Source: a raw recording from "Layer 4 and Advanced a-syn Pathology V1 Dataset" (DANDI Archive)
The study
Alpha-synuclein preformed fibrils, which seed Lewy-like aggregates, were injected into mouse primary visual cortex (V1). Neuronal calcium was then imaged in vivo, in layer 4 at 3-6 months and in another mouse line at an advanced stage of pathology.

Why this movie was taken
It is one of many runs collected to follow V1 activity after injection, and was not chosen for its content. It shows live Scnn1a-Cre:GCaMP8s mouse 1270, 5 months after injection; the file does not say whether it received fibrils or was a control. Two-photon imaging shows GCaMP8s, targeted mainly to layer 4 excitatory neurons; it brightens when they fire and does not label aggregates. Left: fluorescence at fixed contrast. Right: same field, dF/F above each pixel's 30th percentile in this clip, black 0% to white +60%; fine speckle is noise and embossed edges are tissue motion. The run is labelled DG (read as drifting gratings); stimulus times are not stored. The clip is 150 frames, 0-59.6 s, from raw frames 124-723 of 1500 at 10 Hz, 4 averaged per frame (0.4 s), so faster events are blurred. Frames were rigidly aligned and smoothed; bleaching was not corrected. Scale and depth are not given; the view may be rotated or mirrored.

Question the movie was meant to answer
Which labelled cells, if any, change in brightness during the run, when and where, and are any changes shared across the field?

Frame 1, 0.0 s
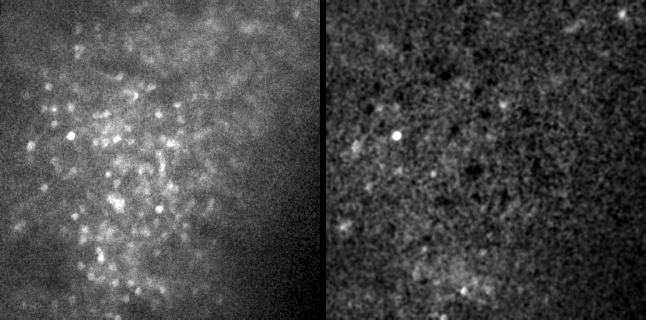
Layer 4 excitatory neurons of mouse visual cortex are mostly quiet here, with one strongly active cell standing out. These neurons normally receive visual drive from the thalamus, amplify it through recurrent connections under local inhibition, and pass it mainly to layer 2/3. Spikes open voltage-gated calcium channels, and calcium binding brightens GCaMP8s, so each transient reports recent firing. Drifting gratings should recruit cells according to their preferred orientation and receptive-field position. The run can therefore show whether cells fire singly or together, though not which cells contain alpha-synuclein aggregates or whether this animal received fibrils.

Dozens of compact somata sit in a hazy background, probably out-of-focus cells and neuropil. Their raw brightness mixes indicator level, focus and resting calcium, so many bright cells disappear in dF/F. The exception, a soma on the flank of the dense cluster, saturates the +60% scale, which suggests a recent burst of spikes. A few scattered cells are modestly raised, and a diffuse patch at one end of the cluster is slightly elevated, perhaps from shared neuropil activity, although slow drift or bleaching could also raise early values. Sparse firing like this is common in healthy cortex, so it does not indicate pathology.

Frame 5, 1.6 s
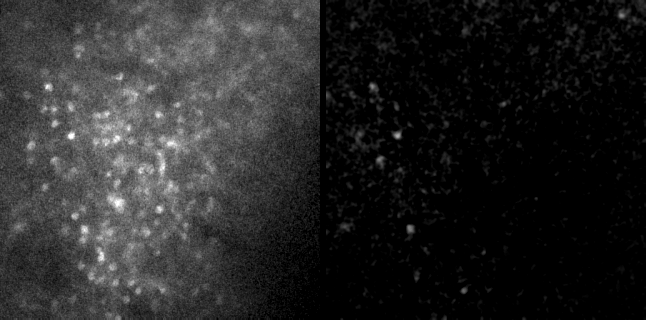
The layer 4 population loses a shared signal, while a few cells keep their own timing. Diffuse fluorescence holds up until about 0.8 s, then falls within two averaged frames, first in the dimmer territory beside the cluster and then almost field-wide, to at or below each pixel's baseline. That is too fast for bleaching, which weakens my earlier suggestion for the diffuse patch. Most haze probably comes from neuropil and out-of-focus cells, so a synchronized drop in input, at a grating's end or a change in arousal, could let calcium clear together. The same somata remain recognizable, arguing against a large focus shift, but slight axial movement could contribute.

The strongly active flank cell decays from saturation by 1.2 s, as expected once a burst ends and calcium is extruded. A neighbour rises at 0.8 s, peaks at 1.2 s and fades, while another cell further along the cluster brightens by 1.2 s and remains raised, suggesting staggered firing rather than one common burst.

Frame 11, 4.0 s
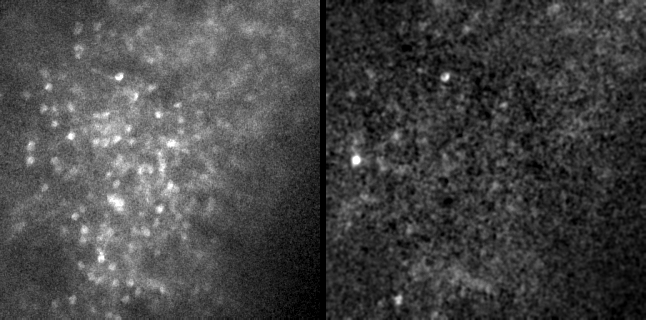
Layer 4 activity passes to a different sparse set of neurons while the shared background partly recovers. A cell on the cluster's outer flank climbs from faint at 2.4-2.8 s to saturation at 3.6-4.0 s. A cell at one end of the cluster follows, emerging at 3.2 s and still brightening at 4.0 s, while one near the opposite end peaks at 3.6 s and has begun to dim. GCaMP8s rises within a fraction of a second, so these slower climbs probably reflect repeated spiking that keeps adding calcium. The previously raised cell further along the cluster fades by 2.0-2.4 s. A new grating could recruit this set, but spontaneous firing would also fit.

Diffuse signal returns by 2.4 s, dips at 2.8-3.2 s, then rises broadly again by 4.0 s. This reversal argues further against bleaching and suits fluctuating neuropil input, though reversible axial motion remains possible. The three cells keep climbing or peak on their own schedules, so the background alone cannot explain them.

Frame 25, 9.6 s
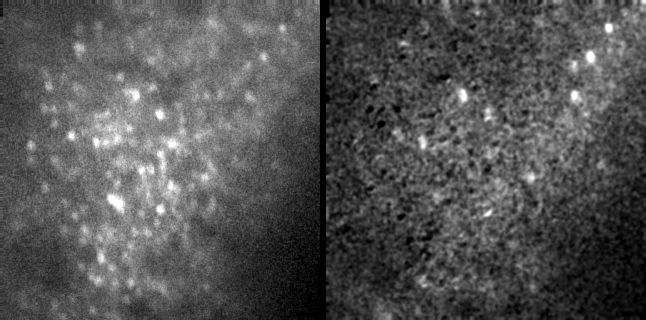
Layer 4 activity turns over cell by cell, then appears to spread into the dimmer territory beside the cluster. The outer-flank cell stays at saturation through 6.8 s, even while the shared haze dips by more than half at 5.2-5.6 s and recovers, so its firing is separate from that background. It halves by 7.2 s, and by 7.6 s its immediate neighbour is bright instead. Others fire in separate episodes: one cell toward an end of the cluster is bright at 4.8 s and again at 7.6 s. Two cells within the cluster build from 6.0-6.8 s to saturation at 7.6 s. Such overlapping but unequal timing suggests that different inputs or tuning drive each cell, perhaps around one grating.

Beyond the cluster, a distant cell brightens by 6.8 s, two more are clear by 8.8 s and another by 9.6 s, while the haze there rises. Local recruitment is plausible, but smeared somata, embossed edges and the loss of several peripheral cells at 9.6 s point to tissue motion, probably partly axial. The newcomers preceding that blur are the stronger evidence for firing, although gradual focus drift could still contribute.

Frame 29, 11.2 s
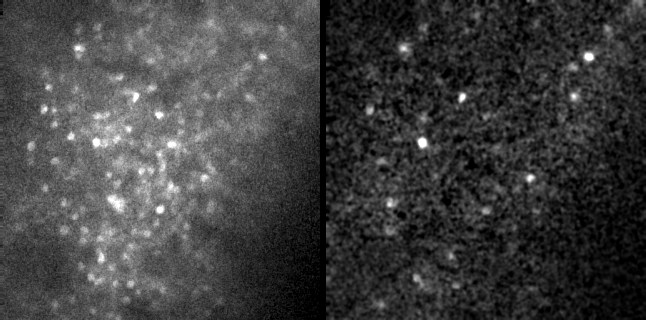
The layer 4 cells beside the cluster were probably firing in their own right, because their signals outlast the disturbance. As the tissue steadies, sharply at 10.4 s and again at 11.2 s after a brief blur, peripheral somata return. One distant cell stays near saturation while two others fade at different rates, which a single focus shift would not readily explain. The haze is higher in the blurred frames and lower in the sharp ones, so the spread I suggested earlier was probably partly motion, although movement-linked arousal could also raise neuropil activity.

Within the cluster, firing remains staggered. A cell on the flank facing the dim territory saturates by 10.0 s and dims from 10.8 s; a second fades faster, consistent with spiking stopping and calcium clearing. One of the two cells that saturated at 7.6 s is still there: apart from a dip in the blurred frames around 9.2-9.6 s, it holds near saturation through 11.2 s. That plateau outlasts a single transient, so this neuron is probably spiking repeatedly. Weaker signals on the opposite side at 11.2 s may be new recruits or cells returning to focus.

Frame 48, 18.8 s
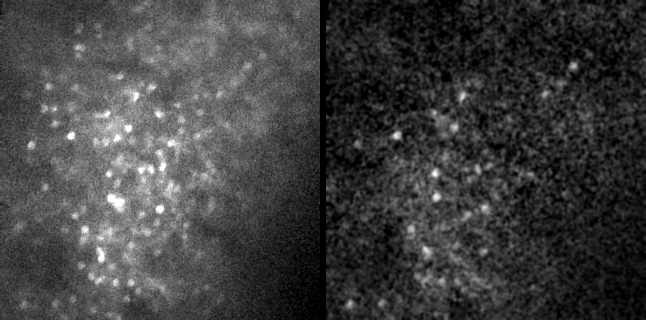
Layer 4 neurons now show two overlapping patterns: a shared signal that rises and falls within seconds, and activity that moves among individual cells. The haze rises at 12.4 s, collapses by 13.6 s, rises again at 16.4 s and drops by 17.6 s while somata stay recognizable, so the previous note's link between haze and blurred frames cannot explain every rise. An outer-flank cell and two at one end of the cluster brighten with both rises and fade between them, as repeated common input would produce, though reversible axial motion remains possible. The saturated cluster cell instead persists through the 13.6 s trough and fades by 15.2 s, after about 7 s of high calcium, so its drive was probably separate.

Two central cells then fire in quick succession: one jumps to saturation at 16.0-16.8 s, and its neighbour, at baseline until 16.0 s, is strongly raised from 16.4 to 17.6 s. In the distant row, peak brightness passes at about the same time from the outermost cell to successive cells nearer the cluster. This could be staggered recruitment, but slow drift through a tilted plane could mimic it. By 18.8 s, several other cells are moderately raised, without a field-wide burst.

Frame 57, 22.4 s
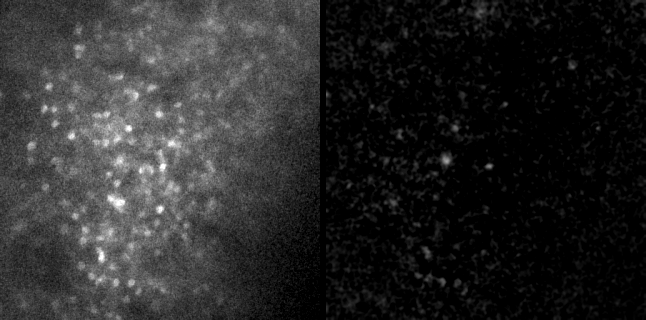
Layer 4 firing passes to a new pair of cluster cells just before the shared signal collapses. The flank cell that opened the run near saturation fires strongly again at 19.2-20.0 s, so it can be recruited repeatedly, and two cells inside the cluster are also strongly active. All three fall sharply by 20.8 s, probably as their spiking stops and calcium is cleared. By then one central cell, which also fired at 16.4-17.6 s, is moderately bright through 21.6 s. A second, modestly raised for the previous 2 s, peaks at 21.6 s. Such offset timing again suggests separate inputs or tuning.

In the distant row, cells farther from the cluster brighten again by 20.0 s and the nearest one dims, so one-way drift no longer explains that sequence well.

Haze builds at one end of the cluster by 20.0 s, then nearly the whole field drops between 21.6 and 22.4 s, leaving the new pair weakly raised. Synchronized loss of neuropil drive could explain this. A small axial shift may contribute, since some peripheral somata soften, but most quiet somata keep over 90% of their contrast against their surroundings, so a large loss of focus is unlikely.

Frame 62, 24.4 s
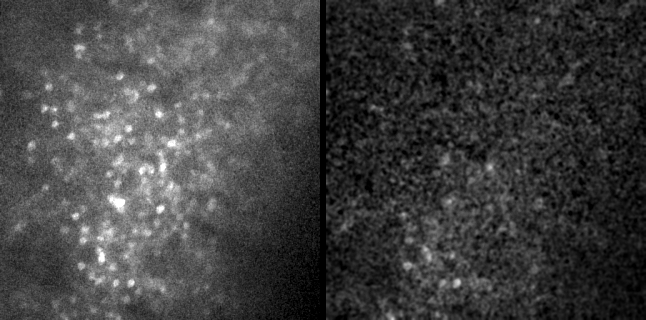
The layer 4 field climbs back from its quiet trough without any cell firing strongly. The shared signal reaches its lowest point at 22.8 s, when the territory beside the cluster is almost entirely at baseline, while one end of the cluster has already begun to brighten. Haze then rebuilds over about 1.6 s, becoming nearly field-wide by 24.0-24.4 s. Resumed synaptic input to the neuropil could produce this graded return, but tilted tissue settling back into focus could also start at one end; smeared somata at 23.6-24.0 s show that movement was occurring.

Somatic signals stay modest. Of the recent pair, one cell holds weakly throughout, whereas its neighbour fades by 23.2 s and reappears at 24.4 s. At the recovering end, an elongated pair of adjoining cells is raised from 22.8 s, and a cell nearer the tip grows clearer by 24.0-24.4 s. These may be weakly recruited neurons, since they stand above the haze, but their rise alongside it leaves shared background or refocusing possible.

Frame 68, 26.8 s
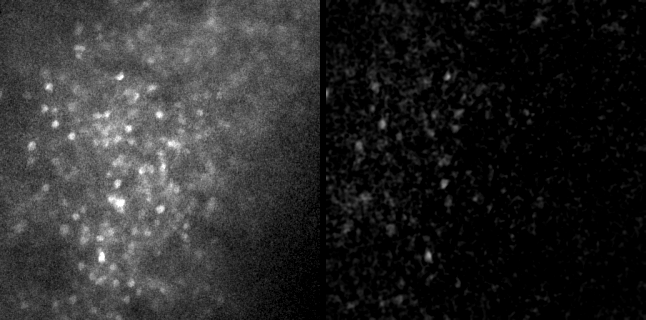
One layer 4 neuron now fires in its own right as the shared signal collapses again. At the cluster end that recovered first, one member of the elongated pair jumps to near saturation by 25.2 s and stays bright through 26.0 s. It is still raised at 26.8 s, when the surrounding haze is almost at baseline. This supports the earlier suggestion of genuine recruitment, probably a burst followed by calcium clearance. A cell inside the cluster, on the side facing the dim territory, peaks earlier, at 24.8-25.2 s, and has largely faded by 26.0 s, so the two were probably driven separately.

Haze is broad at 26.0 s, then drops first in the dim territory and spreads across the cluster by 26.8 s, leaving the outer flank weakly raised. Staggered loss of neuropil drive could do this. However, outer-flank somata look crisp while several at the cluster's end have softened, so tissue tilting through the focal plane may explain both the drop and the modest flank signals.

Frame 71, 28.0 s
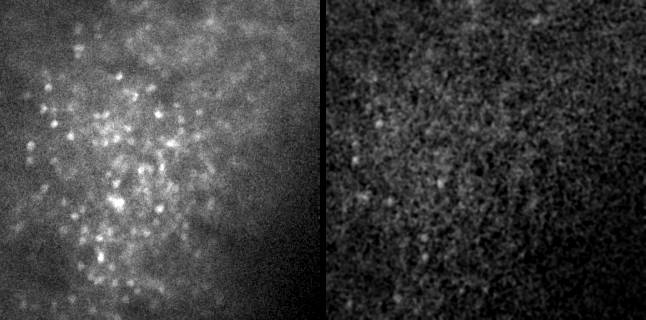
The layer 4 population stays sparsely active while its shared background flickers instead of recovering smoothly. Haze rises modestly at 27.2 s, falls back at 27.6 s, then jumps by 28.0 s across nearly the whole field, including the sparsely labelled territory. Brief neuropil input could produce this, since GCaMP8s rises within milliseconds of a spike in mouse visual cortex [PMC10060165], well inside one averaged frame. The somata also shift slightly together over this interval, so tissue movement may contribute.

The strongly active member of the elongated pair is still moderately raised at 27.2 s and stays only weakly raised at 28.0 s despite the returning haze, consistent with calcium clearing after its burst. On the outer flank, one cell is brightest at 27.2-27.6 s, then dims as its adjoining neighbour, clearer from 27.2 s, becomes the brighter of the two. Staggered firing could explain this handover, but such modest signals could also come from displacement. A cluster cell stays moderately raised throughout, with no new strong burst.

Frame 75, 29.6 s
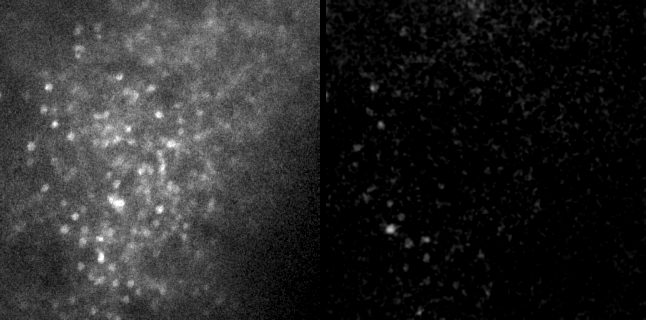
Layer 4 loses its shared signal again, while one neuron at the cluster's outer edge becomes its most active cell. Haze persists through 28.8 s, falls sharply by 29.2 s, lingering longest around the end of the cluster near this cell, and is almost gone at 29.6 s. The edge neuron stands out at about 45% above baseline at 29.2 s and falls only slightly as that background disappears, so shared neuropil signal cannot explain it. It probably fired a burst, with calcium still elevated. A nearby cell brightens with it but fades by 29.6 s, suggesting a briefer response.

Movement remains a caveat: somata smear at 28.8 s and another cell slips into view at the field's border just before the collapse. Yet many somata are crisp at 29.6 s, so simple loss of focus does not account for the drop; reduced neuropil drive or an axial shift could.

Two outer-flank cells raised at 28.4 s reappear after the blur, consistent with modest sustained firing, while the cluster cell that had held steady fades by 28.4 s.

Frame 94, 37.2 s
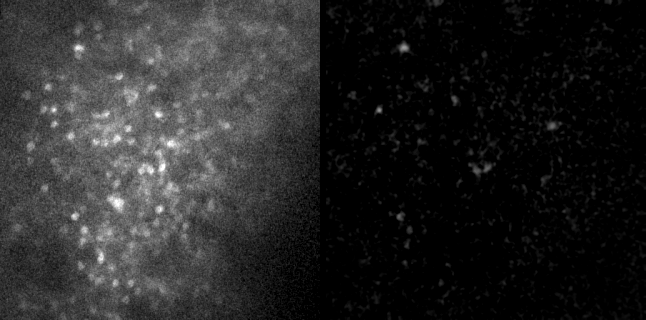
Layer 4 firing moves along the cluster's outer flank and then to a separate set of neurons, while the shared signal rises and falls twice. The edge neuron that burst earlier stays raised through 32.0 s, longer than a single transient usually lasts with GCaMP8s, so it probably kept spiking. One outer-flank cell is already strong by 31.2-31.6 s, and at 32.0 s a second saturates, far brighter than its adjoining neighbour; both are only weakly raised at 33.6 s. By 36.0 s a neuron off the opposite end of the cluster is strongly active. An outer-flank cell follows, peaking near saturation at 36.8 s. Both lose signal by 37.2 s, but the first still stands clear as the haze vanishes, which argues for its own burst. An adjoining group in the cluster and a distant cell in the dim territory then stand out weakly.

Haze gathers mainly beside the edge neuron's end of the cluster and in the dim territory at 30.8 and 34.8 s, becomes broader by 32.0 and 36.0 s, then collapses. Its troughs at 30.0 and 34.4 s are about 4 s apart. Repeated neuropil input, possibly grating-driven, would fit, but so would recurring tilt of the tissue through focus.

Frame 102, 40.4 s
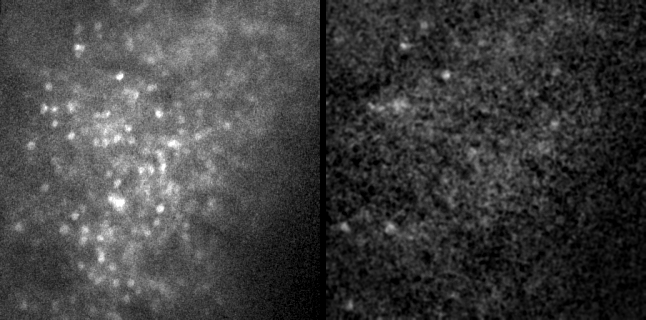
Layer 4 goes almost silent, then a shared signal returns together with a new sparse set of active cells. The neuron beyond the cluster's end loses its signal by 38.4 s, as expected once its burst stops and calcium is cleared. The adjoining cluster group outlasts it only slightly, and by 38.8 s nearly every cell is at baseline. The haze itself touches baseline at 38.0 s.

Haze creeps up from 39.2 s, then roughly triples within one averaged frame to become almost field-wide at 40.4 s. A cell at the cluster's end leads this rise, standing out by 39.6 s and brightening further, while the neuron beyond it returns modestly. An outer-flank cell and the diffuse patch around it brighten mainly with the late jump, so much of that signal may be neuropil. Two cells toward the opposite end, on the outer side, are clear by 40.4 s. The early start at the cluster's end suggests local firing ahead of rising neuropil input, perhaps grating-driven. Somata shift together by much less than a cell's width and stay recognizable, so lateral movement explains the haze poorly, though an axial shift remains possible.

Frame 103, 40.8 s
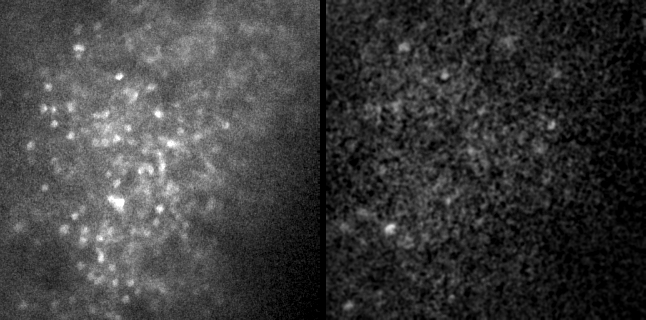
The layer 4 population loses part of the shared signal that had just rebuilt, while its active cells diverge. Of the two cells toward the cluster's opposite end, the one nearer the cluster brightens further as the haze thins, so it is probably still spiking, while its outer partner fades. The cell at the cluster's near end dims along with its surroundings, so this could be lost background or the start of calcium clearance, while the neuron beyond it stays modestly raised. A distant cell at the edge of the dim territory also holds.

The signal around the outer-flank cell drops most, along with the diffuse patch around it. Losing soma and surroundings together within one averaged frame suggests that neuropil signal or displacement contributed. The tissue shifts slightly here and several somata look sharper, so motion may explain part of the haze loss too, alongside waning input.

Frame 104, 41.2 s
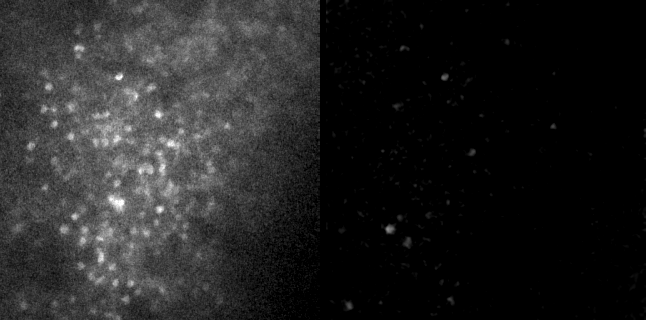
Layer 4 loses its shared signal almost everywhere at once, leaving a few separately active neurons. The haze drops to or below baseline within one averaged frame, about 4 s after its previous collapse at 37.2 s. Somata stay recognizable, nearly in place and with most of their contrast, so lateral movement or a large focus shift explains the drop poorly. The sparsely labelled territory darkens too, but the fluorescence lost there is much smaller and roughly in proportion to what was present. Display light leaking into the detector should instead add a similar amount everywhere. Falling neuropil drive, perhaps at a grating's end, is therefore the better explanation, though a small axial shift could add to it.

The outer-side cell near the cluster's far end dims but remains brightest, consistent with calcium clearing or weaker continued spiking. Its outer partner is gone, while a cell slightly farther inside persists faintly. The cell at the cluster's near end outlasts the neuron beyond it. A cell inside the cluster stays faintly visible as the haze goes, probably from its own modest firing.

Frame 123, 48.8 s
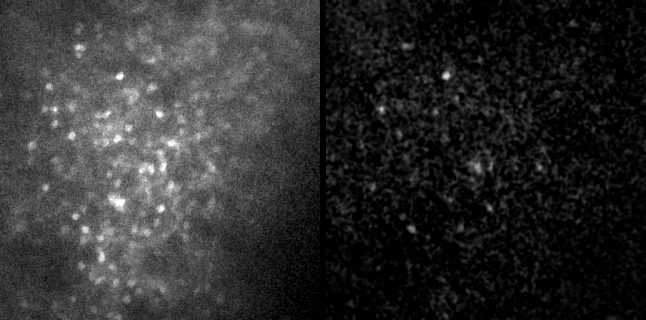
One layer 4 neuron at the cluster's near end dominates the field, probably through sustained or repeated spiking, while the shared signal keeps swinging around it. It is moderately raised at 42.4 s and saturated from 42.8 to 44.8 s. As the haze falls to its lowest level so far at 45.2-45.6 s, when almost nothing else remains visible, this cell still stands about 40% or more above baseline. It is near saturation again by 46.4 s, stays high to 48.4 s and dims by 48.8 s. GCaMP8s normally decays faster than that after isolated spikes, so fresh calcium entry likely kept the signal high.

Other cells take separate turns. Near 44.0 s an outer-flank cell and a central one are briefly strong. A neuron on the flank facing the dim territory is bright by 44.8 s, persists weakly through the trough and rises again by 48.0 s. Near the far end, a cell slightly inside the earlier active one is bright from 46.8 to 48.4 s. An outer-flank cell and an adjoining central group are modestly raised by 48.8 s.

Haze builds to 44.4 s, collapses within two averaged frames, and recovers to another peak at 48.0 s. This trough comes about 4 s after that at 41.2-41.6 s. Somata hold nearly in place, so neither shared input nor tissue motion readily explains the dominant cell.

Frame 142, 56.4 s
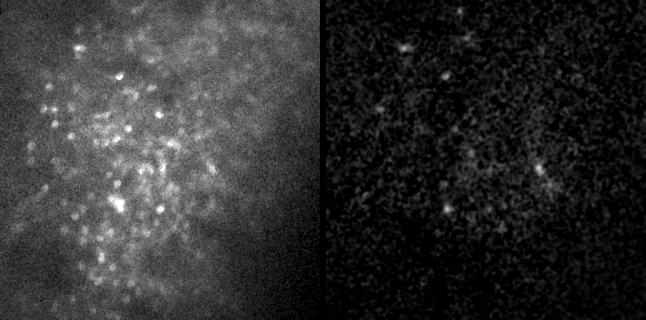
Two layer 4 neurons fire strongly as the shared signal peaks, and then their calcium falls at different rates. One lies on the flank facing the dim territory, is only weakly raised at 50.0-51.2 s and leads by a frame at 52.4 s; the other, inside the cluster beside the brightest raw somata, barely stands out before both saturate at 52.8 s. When the haze collapses by 53.6-54.0 s, the flank neuron stays clearly raised while the cluster neuron becomes faint, suggesting a longer burst in the first. Both return at 54.8 s and again by 56.4 s, each time as haze rebuilds, so renewed input may drive them, although background contributes and the flank soma looks elongated at 56.4 s.

The previously dominant near-end neuron stays weakly raised throughout, even in the troughs, consistent with reduced but continuing firing.

The deepest troughs, at 50.0 and 53.6-54.0 s, are about 4 s apart, like those at 37.2, 41.2 and 45.6 s, although a shallower dip at 51.6-52.0 s falls between them. A repeating grating could impose that spacing through neuropil drive. Somata barely shift and keep most of their contrast, but a small axial motion remains possible.

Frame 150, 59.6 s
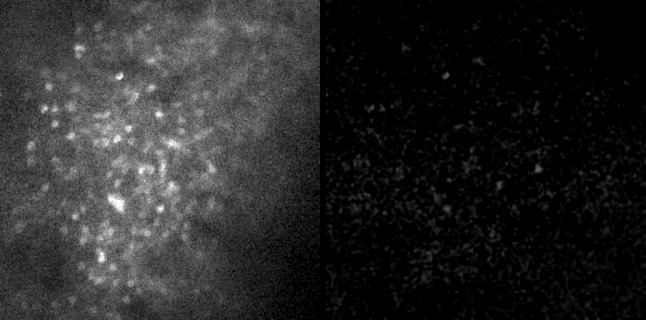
Layer 4 falls quiet as the shared signal peaks once more and collapses, leaving only weak calcium in a few cells. Haze is almost field-wide at 56.8 s, when a small group of central cluster cells also rises and the neuron beyond the cluster's near end is the brightest cell, at about 40% above baseline. The haze is gone by 57.2 s and the group by 57.6 s, so the group may have fired briefly or simply followed the background. The neuron beyond the end stays faintly visible into the trough, as expected if it had its own burst. This trough again comes about 4 s after the last, which fits a repeating grating driving neuropil. Slow bleaching may lower late values, but cannot cause so sharp a drop.

The neuron on the flank facing the dim territory stays weakly raised through 59.6 s, outlasting the haze. Its return at 56.4 s was therefore probably partly its own firing, continuing at a low rate. The cluster neuron beside the brightest somata persists more faintly, but its crescent-like outline suggests displacement. Weak flickers at 58.0 and 59.6 s bring no clear new burst.

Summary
Layer 4 excitatory neurons normally relay thalamic visual input to layer 2/3. Their spikes admit calcium, which brightens GCaMP8s. Here, small, changing sets of cells fired over a fluctuating shared background. One flank cell was strongly active at 0 s, decayed by 1.2 s and fired strongly again at 19.2-20.0 s. An outer-flank cell stayed strong from about 3.6 to 6.8 s. A cluster cell and a distant cell then held high signals for about 7 s each, within 6.8-16.4 s, partly confounded by motion, and two central cells fired in succession at 16.0-17.6 s. Later episodes included a cluster-end cell (25.2-26.0 s), an edge cell from 29.2 s, outer-flank cells at 32.0 and 36.8 s and a cell beyond the cluster at 36.0-36.8 s. A near-end neuron stayed high from 42.8 to 48.4 s, probably by repeated spiking, and two cells peaked together at 52.8 s. Haze repeatedly rose and collapsed, most deeply at 41.6, 45.6, 53.6-54.0 and 57.6 s. The field ended quiet at 59.6 s. Neuropil input is the likeliest source of the shared swings, with some axial motion possible.

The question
The movie answers this partly. Individual labelled cells clearly brighten and fade, mostly at different times, in the cluster, on its flanks and in the dimmer territory. The best evidence is the flank cell at 0 s, the edge cell outlasting the haze at 29.2-29.6 s, and the near-end cell at 42.8-48.4 s, which stayed about 40% or more above baseline when the rest of the field went dark at 45.2-45.6 s. Distant cells at 8.8-11.2 s are less certain because of motion. Some changes are shared nearly field-wide, notably the drops at 21.6-22.4, 40.8-41.2, 44.8-45.2 and 56.8-57.2 s. In the larger late drops, bright and dim territory lose similar fractions of their fluorescence and quiet somata keep over 90% of their contrast. This argues against a large focus shift or uniform display light, but their neural origin is unproven. Without stimulus times, tuning cannot be judged. Neither aggregate effects nor fibril treatment can be inferred.

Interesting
1. In the second half, the shared signal's main troughs come about 4 s apart (near 30.0, 34.4, 38.0, 41.6, 45.6, 50.0, 54.0 and 57.6 s), with shallower dips between some of them; in the first half the rhythm is weak. A 4.0 s period is also the strongest in five other runs, two from this mouse and three from other mice, though barely so in one. Its peaks fall at similar times relative to the start of each recording. That favours a stimulus cycle over spontaneous arousal or movement. In layer 2/3 of mouse visual cortex, neuropil responds to gratings more reliably than nearby somata [PMC5519560], so neuropil drive fits; blood-vessel changes also alter fluorescence during gratings [PMC12119086]. The spacing is fairly secure, its cause is not. Test with stimulus timestamps, all 1500 raw frames, a shuttered-laser control and a second, calcium-insensitive channel.

2. Three neurons (one in the cluster, one distant, and the near-end cell) hold high signals for roughly 5-7 s, while most others take briefer turns. They may receive prolonged preferred drive or be unusually excitable. I am fairly confident of the sustained calcium, especially in the near-end cell, but the display saturates and hides changes at the top, and the cause is unknown. Test with spike inference, repeated orientations and targeted electrophysiology.

3. A bright central group stays prominent in the raw image throughout, yet its average dF/F hardly exceeds the field's. Two cells at its edges do fire strongly, at 19.6 and 52.8 s, so the group is not silent as a whole. In the rest, high resting calcium, strong indicator expression or impaired health could contribute. The contrast is clear, but the percentile baseline hides sustained elevation, so the interpretation is a guess. Test with calcium-lifetime imaging, checks for nuclear filling, and matched histology for aggregates.

